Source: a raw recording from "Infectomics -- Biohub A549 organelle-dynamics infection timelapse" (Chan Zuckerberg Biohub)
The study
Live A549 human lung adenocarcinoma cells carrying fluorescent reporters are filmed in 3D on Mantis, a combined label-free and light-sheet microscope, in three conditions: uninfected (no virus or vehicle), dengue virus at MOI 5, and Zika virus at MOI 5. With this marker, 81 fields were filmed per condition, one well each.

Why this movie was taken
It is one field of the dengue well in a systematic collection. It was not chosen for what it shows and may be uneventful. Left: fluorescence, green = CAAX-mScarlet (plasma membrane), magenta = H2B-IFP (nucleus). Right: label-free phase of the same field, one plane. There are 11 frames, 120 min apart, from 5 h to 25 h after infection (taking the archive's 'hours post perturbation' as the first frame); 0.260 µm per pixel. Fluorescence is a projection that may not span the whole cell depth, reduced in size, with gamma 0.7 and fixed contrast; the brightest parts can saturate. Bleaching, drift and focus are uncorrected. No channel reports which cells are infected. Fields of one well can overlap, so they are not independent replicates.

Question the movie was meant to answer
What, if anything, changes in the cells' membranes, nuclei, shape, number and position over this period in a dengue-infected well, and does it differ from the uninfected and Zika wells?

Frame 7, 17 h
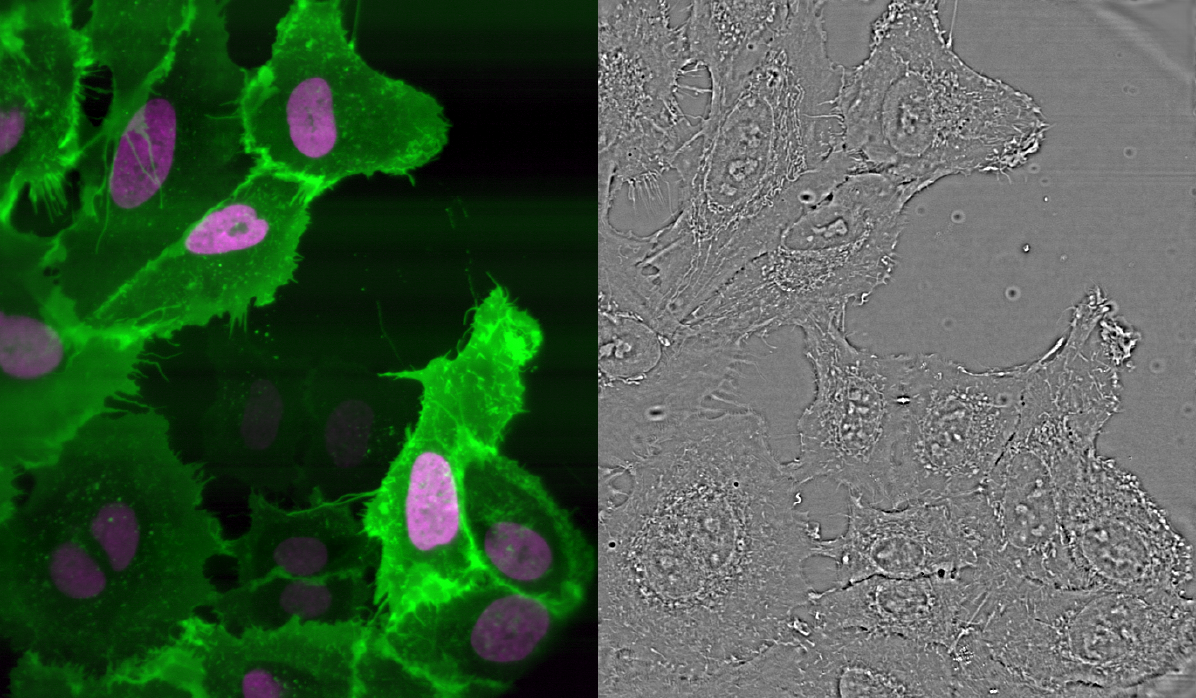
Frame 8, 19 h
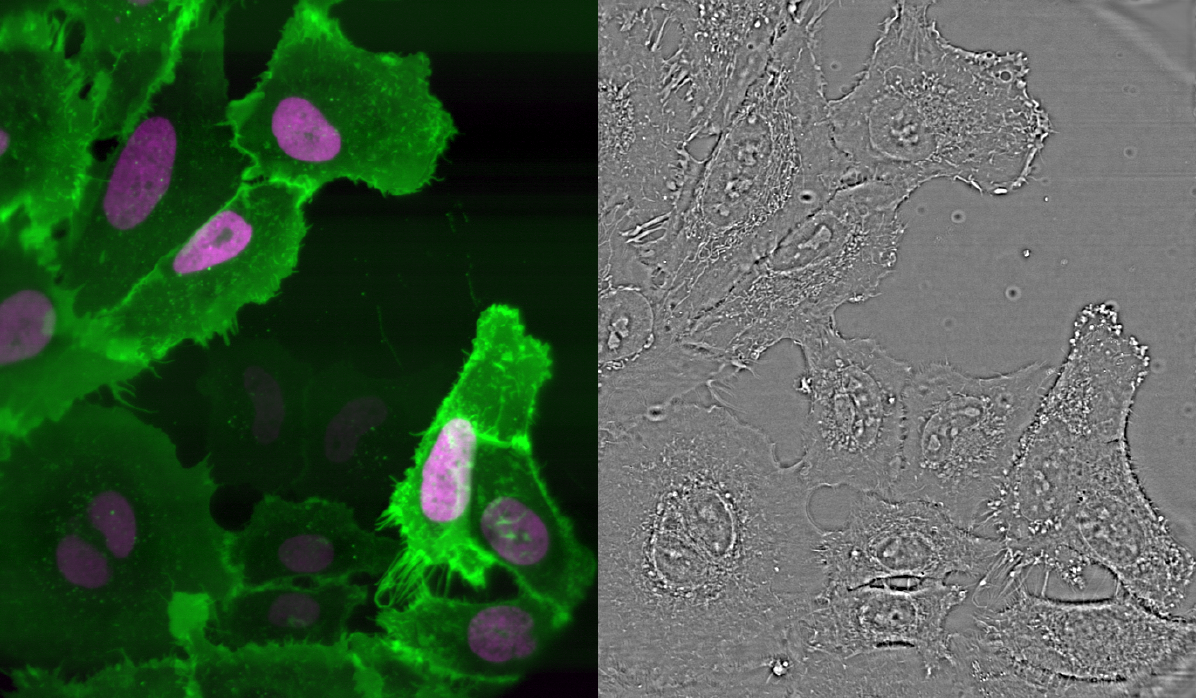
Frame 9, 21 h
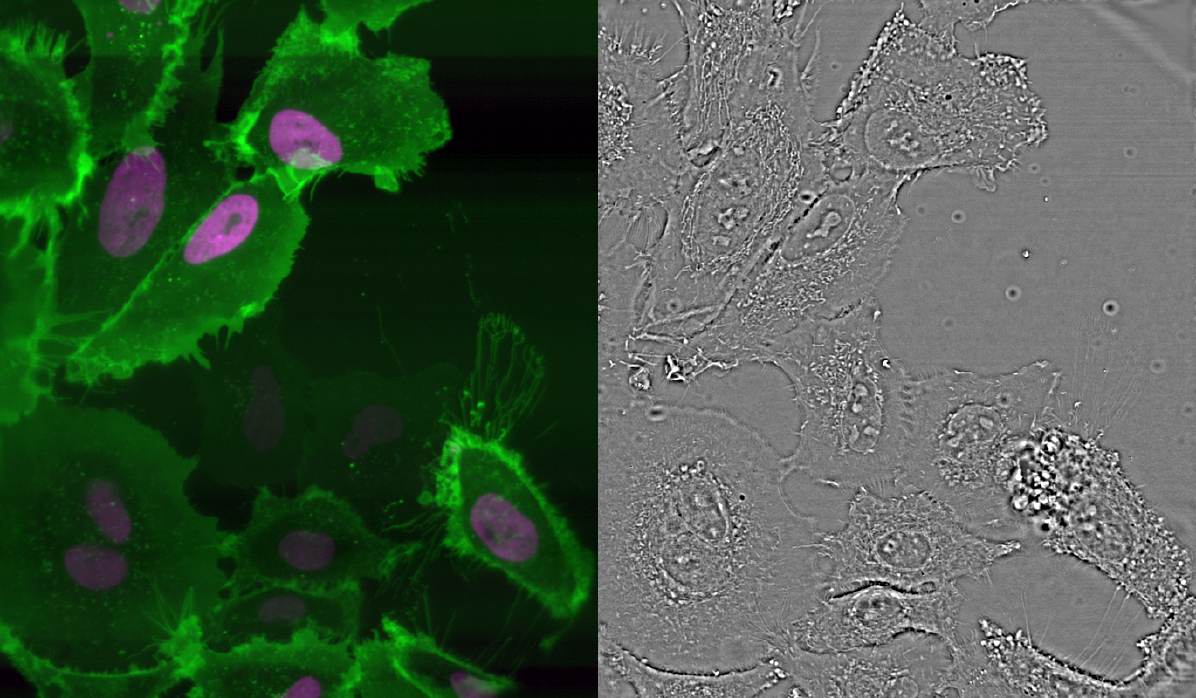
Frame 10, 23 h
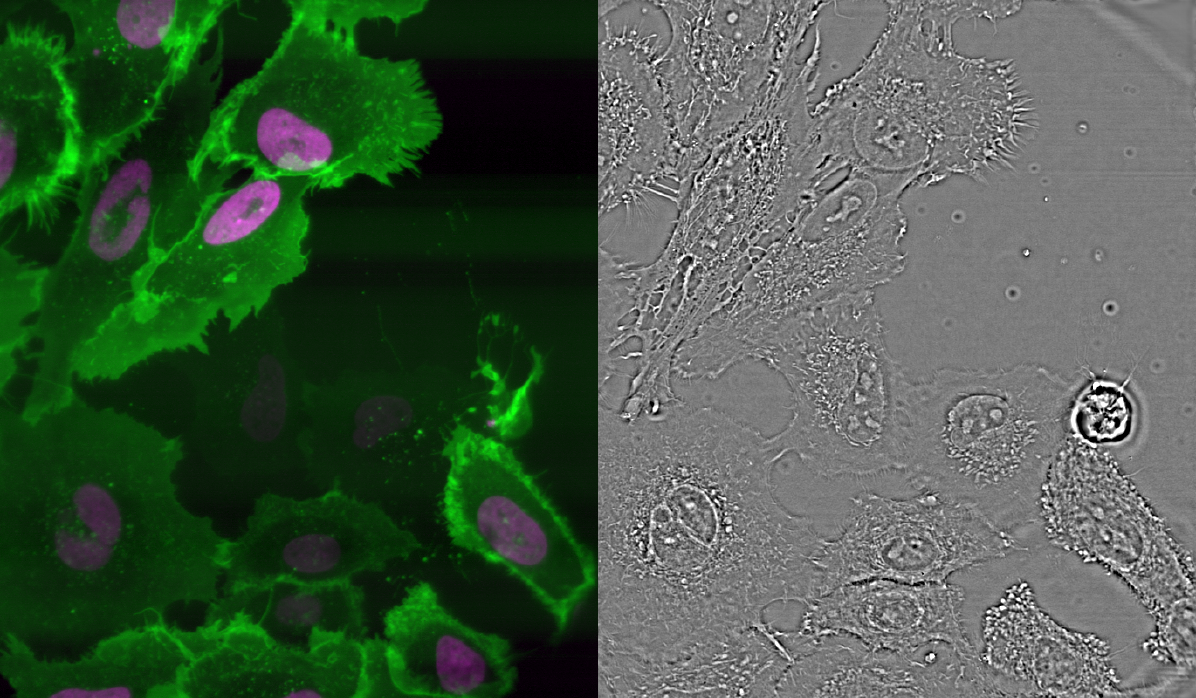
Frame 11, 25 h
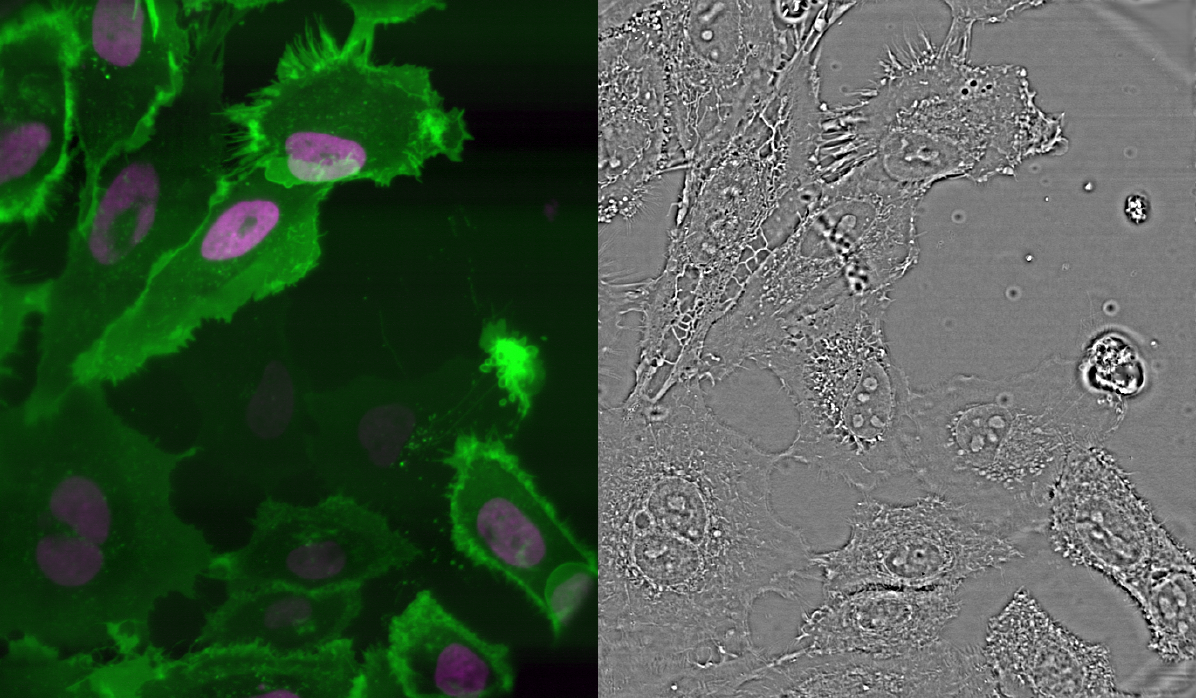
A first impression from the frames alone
A nearly unlabelled cell gains bright CAAX puncta after its strongly labelled neighbour collapses. From 21 to 23 h, puncta much brighter than this cell's own membrane appear beside its nucleus, facing the corpse, and they are still there at 25 h. A cell with so little CAAX-mScarlet is unlikely to make such bright vesicles, so they may be taken up from the dead cell's blebs or torn retraction fibres. Epithelial cells are known to engulf apoptotic fragments. In this well, uptake could also be a route for passing on material from an infected cell. Concentration of the cell's own endosomal CAAX is the main alternative.

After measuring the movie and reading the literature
Dim cell's spots brighten beside dying neighbour
One faintly labelled lung cell already carried bright membrane-marker spots, and these roughly doubled between images taken two hours apart as its brightly labelled neighbour died and tore away; uptake of debris is one possible reason, but it was not shown.

Whether the dim cell took up its dead neighbour's debris cannot be told from this movie: no optical sections, donor-specific colour or lysosome marker are available, and no fragment can be followed across two-hour steps. What can be tested is whether the spots appear when and where claimed.

A faintly labelled A549 cell divides between 15 and 17 h. Its right daughter borders a strongly CAAX-labelled cell that at 21 h is blebbing and tearing off the substrate, leaving retraction fibres. In this one daughter, spots above 30 units number 14, 31 and 25 at 21, 23 and 25 h, and integrated signal is 1514, 3337 and 3159 per 1000 px. The left daughter goes 10, 6, 0 and 770, 861, 380. Drift is below a pixel and a static fibre fades smoothly. However, a moderately dim cell below also rises (5529, 18552, 17098). It touches debris, so it is a poor control, but the rise is not unique to the right daughter. Smaller, coarser discs also weaken the effect.

Nor is it a first appearance. The mother has spots of 322, 245 and 205 at 9 h and an integrated signal of 3022 at 15 h; the right daughter already leads the left at 17-19 h. This largely meets one of the reader's refutation criteria. A dim cell in an uninfected field has as many spots above 30, though fewer very bright ones. Dim cells here can therefore hold bright puncta without an evident corpse.

The spots are scattered through granular cytoplasm at 23 h and clustered beside the nucleus at 25 h, which suggests internal vesicles. Yet two fibres join the corpse to that cluster and 88% of its spots lie in the dead cell's former footprint, so some may lie on or under the cell. The projection cannot distinguish these, and a change in which part of the cell it captures could itself produce the rise. The far-red/green ratio gave conflicting answers. I put internalised donor membrane added to existing puncta at about 40%, own vesicles or slab changes at 30%, and surface debris at 25%.

A dim cell beside a corpse in one other dengue field shows a similar rise, also after an earlier high. The nearest paper opened shows dying, influenza-infected A549 cells leaving fibre footprints that become vesicles and can pass on infection; macrophage uptake was shown for fibroblast footprints. Airway epithelium is known to engulf apoptotic cells. Little is left as new, and nothing here tests dengue transfer.

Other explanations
1. The cell's own vesicles concentrating, or moving into the projected slab (about 30%). For: puncta predate the death; the mother reached 3022 at frame 6; the cell below also rises at frame 10. Far-red signal at puncta exceeds the random-position null at frames 7-10 in the right daughter (ratio 0.015-0.025) and left daughter (0.034-0.109), as lysosomes might show; it does not at frame 11 (right 0.33 against 0.07±0.24; left only two spots). Against: no rise in the left daughter and a fading static fibre, though neither excludes a cell-specific change in height.
2. Debris or fibre tips lying on or under the cell (about 25%). For: fibres reach the cluster; 88% of frame 11 spots lie in the bright cell's frame 7-8 footprint, against 30% of the measured area. Against: only 39% of frame 10 spots do, against 20% of area, and the spots regroup.
3. Uptake from the living bright cell (about 5% as sole cause): could explain the earlier asymmetry, less well the later step.
Colour test, inconclusive: excluding the nucleus the right daughter's red/green ratio falls 0.022, 0.015, 0.006 in frames 9-11, towards debris (0.001-0.010), but frame 6 was also 0.004, and with the nucleus included it did not approach debris: 0.040, 0.030, 0.031.

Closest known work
Nearest, opened by passages: PMC12528690, 'footprint of death'. Same: apoptotic A549 cells (there influenza-infected) retract and leave membrane fibres that round into vesicles. It shows macrophages engulfing such vesicles from fibroblasts, and vesicles from infected A549 cells passing influenza to A549 cells. Different: dengue well with unknown infection status, CAAX marker, an epithelial neighbour, internalisation not shown. What would be new is only the dengue setting and direct imaging of an epithelial acceptor; neither is established here.
PMC7448217 (opened by passages): airway epithelial cells engulf apoptotic cells, measured by flow cytometry.
PMC10837083 (not opened; abstract): epithelial efferocytosis of Salmonella-infected enterocytes.
PMC9023195 (not opened; abstract): migrasomes from living cells are taken up by neighbours.
PMC8074074 (not opened; abstract): H5N1 influenza passes between MDCK cells by trogocytosis. One dengue search found no equivalent, which is too little to claim absence.

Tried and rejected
A first spot count masked out parts of the dim cell; it was replaced and checked on overlays. Its values were R >30: 4, 16, 2 and L: 0, 0, 0 at frames 9-11, with frame 11 mostly masked. Footprint overlap and red/green ratio did not decide the origin. The cell below fluctuates widely, a warning against reading one rise as uptake. Disc centres in other movies were set by hand and backgrounds vary with light-sheet stripes, so those comparisons are qualitative; uninfected frames 3-5 gave 0, 7 and 1 spots >30 in small masked areas. Raw-data route: the projection may omit part of the depth and merge layers, so it could create or alter the rise and the apparent location inside the cell; 8-bit display also makes the red ratios coarse.

